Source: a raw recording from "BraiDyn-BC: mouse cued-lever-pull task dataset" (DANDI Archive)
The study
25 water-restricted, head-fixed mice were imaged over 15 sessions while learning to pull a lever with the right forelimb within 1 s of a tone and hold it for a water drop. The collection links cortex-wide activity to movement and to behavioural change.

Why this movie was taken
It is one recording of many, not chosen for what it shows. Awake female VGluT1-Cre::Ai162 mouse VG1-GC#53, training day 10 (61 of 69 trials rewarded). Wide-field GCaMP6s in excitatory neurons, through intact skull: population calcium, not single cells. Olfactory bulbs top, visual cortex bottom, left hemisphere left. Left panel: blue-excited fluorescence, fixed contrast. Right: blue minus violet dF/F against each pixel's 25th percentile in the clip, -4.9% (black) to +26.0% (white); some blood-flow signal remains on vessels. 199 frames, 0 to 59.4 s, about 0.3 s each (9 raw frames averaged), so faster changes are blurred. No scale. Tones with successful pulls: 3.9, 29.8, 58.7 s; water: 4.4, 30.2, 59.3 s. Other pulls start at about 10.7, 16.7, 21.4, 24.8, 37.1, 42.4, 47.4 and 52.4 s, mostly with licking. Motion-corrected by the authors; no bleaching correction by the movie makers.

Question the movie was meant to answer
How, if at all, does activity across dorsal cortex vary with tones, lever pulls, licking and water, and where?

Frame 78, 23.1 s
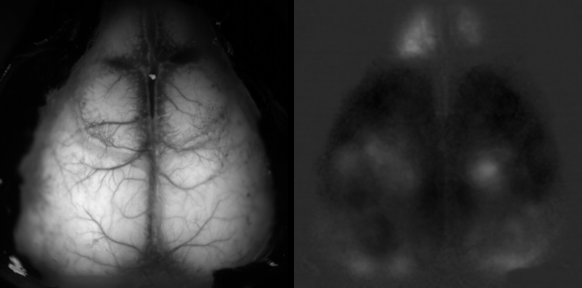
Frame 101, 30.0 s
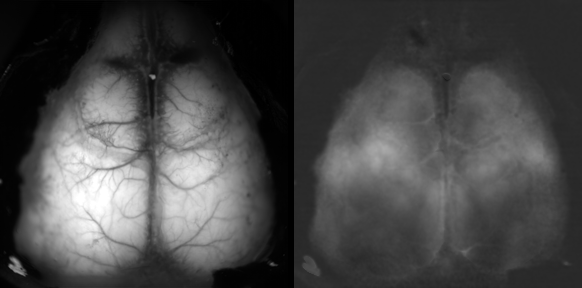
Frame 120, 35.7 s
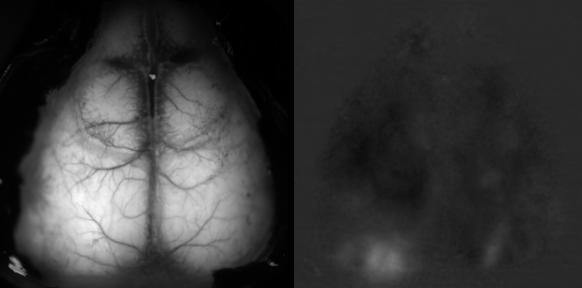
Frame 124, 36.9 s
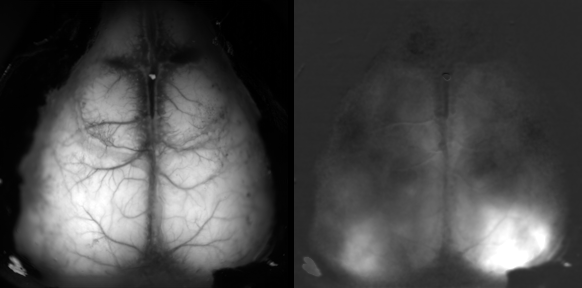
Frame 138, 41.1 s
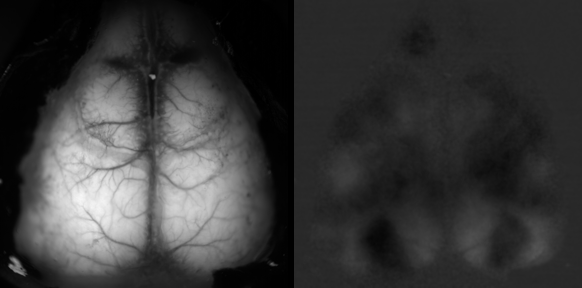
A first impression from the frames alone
Olfactory bulbs stay low during licking and surge only when it stops. During the long bout after the second reward the bulbs stay only slightly raised until licking ends at 32.8 s, then are strongly raised at 33.9 s while cortex has been active for seconds. The same lag follows other bouts (39.0, 44.1, 49.2, 54.3 s). Before several pulls, and still at 59.4 s, the left bulb is below reference, so there is a low phase as well as a rebound. Sniffing that pauses with action and licking and then resumes would fit, as would top-down inhibition during action. Slow blood flow is an alternative.

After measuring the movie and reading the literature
Olfactory bulbs peak about 1 s after licking
In three trained mice, calcium activity over the smell centres usually peaked about one second after a bout of licking ended (43 of 47 bouts), but it began to climb before then and in several long bouts was as high during licking, so a plain delay explains most of it without licking holding it down.

The decisive test of mechanism, respiration, could not be run, and the test that could be run went against suppression. A purely positive response to the pull or lick record, delayed about 1 s, reproduces the late bulb peak in this movie (model 1.08-1.17 s after lick end, observed 1.14 s) and most of its dependence on bout length (slope 0.76-0.98 v 1.27). The bulb need not be held down for the lag to appear.

What is seen is a repeatable delay. In the named bout the left bulb stays near 3% while cortex is at 5-8%, then reaches 6.9% at 33.9 s, after licking ends at 32.8 s and the lever is released at 33.2 s. The peak follows lick end in 10 of 10 bouts here and 43 of 47 over five awake movies from three mice. In short bouts, longer ones peak later (n=38, p=0.0003), so the finder's own refutation, a fixed delay from pull onset, fails.

What does not hold is the rule in the title. About 39% of the rise is done by lick end. Of seven scorable long bouts, three surge clearly afterwards, one is level and three are reversed. In the same mouse on day 6 the bulb averages 5.1% through 8 s of licking and falls after it stops, the lever still held. 'Left more than right' is display damping of the dimmer bulb (raw 13.0 v 12.8%). The 'low phase' is decay to rest against a percentile baseline.

One thing remains unexplained: the named plateau is lower than the delayed model predicts (2.9 v 5.2%), and an offset kernel predicts best in two of five movies. Paused sniffing could do that, but so could a different level of arousal, and fixed delays also fail over all bouts in two movies.

The likeliest cause, inferred, is a slow arousal and breathing state. The source paper reports bulb traces closely matching pupil dilation around pulls, and bulb population activity rises with sniff bursts without odour in head-restrained mice (PMC3610170). Indicator decay and 0.3 s averaging may add to the lag. Blood flow is unlikely to dominate, since raw and subtracted traces agree (r=0.99), but there is no GFP control.

New beyond the source is the timing against lick end. Aligning the dataset's pupil and face videos, plus a nasal sensor, would decide the cause.

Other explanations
1. Sniffing limited during licking and released afterwards (about 15%). For: low plateau then jump in the named bout, clear after-surges in 3 of 7 long bouts, offset kernel best in 2 of 5 movies. Against: 3 of 7 long bouts reversed, rise starts before lick end, delayed positive model gives the lag without suppression. Respiration untested.
2. Top-down inhibition during action (about 5%): same evidence; low level before pulls looks like rest. Untested.
3. Blood flow or motion (about 8%). Against: raw blue has the same course; in this movie display/raw slope for bulb blocks with F0 4000-6000 is 0.96 (n=16) v 0.83 in equally bright cortex, in 16130846 0.72 v 0.68, so violet subtraction removes little. For: violet is not shown separately, the damping is only inferred, no GFP control.
4. Lever release or post-bout movement rather than lick end (about 7%). In this movie pull-end SD 0.36 s is as tight as lick-end SD 0.40 s and the pull record fits better (r 0.68 v 0.59); lick fits as well or better in the other four.

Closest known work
Nearest: PMC12307678 (opened, passages): same dataset; OB time course around pulls matches pupil dilation. Left as new here: peak about 1 s after lick end with bout-duration dependence.
PMC3610170 (opened, passages): head-restrained mice, mitral/tufted calcium; population activity rises with fast sniff bursts without odour; no licking task, sniffing measured.
PMC7378796 (opened, passages): bulb input and output neurons lock to sniffs, changed by brain state; no licking or lever task in the passages read.
PMC13116878 (opened, passages): basal bulb activity depends on airflow, cholinergic input and brain state; no action timing.
PMC9298976 (opened, passages): rewarding brain stimulation in rats facilitates bulb sniffing rhythm before locomotion; electrical recording.
PMC4887653 (not opened, abstract only): brainstem coordination of sniffing with other orofacial actions.

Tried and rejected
Onset-only timing: rejected for bouts <1.5 s (slope 1.13 with permutation within movie, p=0.0003, n=38). Bouts from one mouse are not fully independent.
Suppression as the necessary reason for that slope: rejected, a delayed positive filter suffices here.
Universal offset locking: rejected. Offset kernels do worse than the lick box in 16130940 (0.15 v 0.27), 16130925 (0.39 v 0.56) and 16130846 (-0.03 v 0.10); slopes over all bouts are 0.04 in 16130944 and -0.13 in 16130940.
Duplicates, clipping, left-right asymmetry, violet-subtraction artefact: see above.
Averaging and excerpting: 0.3 s averaging cannot make a 1 s lag but blurs sniffs and pauses; indicator decay and wide-field pooling can lengthen and merge responses, so part of the lag may be indicator kinetics. The 25th-percentile baseline of a 60 s clip creates the 'below reference' phase.
Not run: respiration and pupil alignment, GFP control, violet trace, odour control; none is in the files. Ten searches found no bulb calcium aligned to lick end.

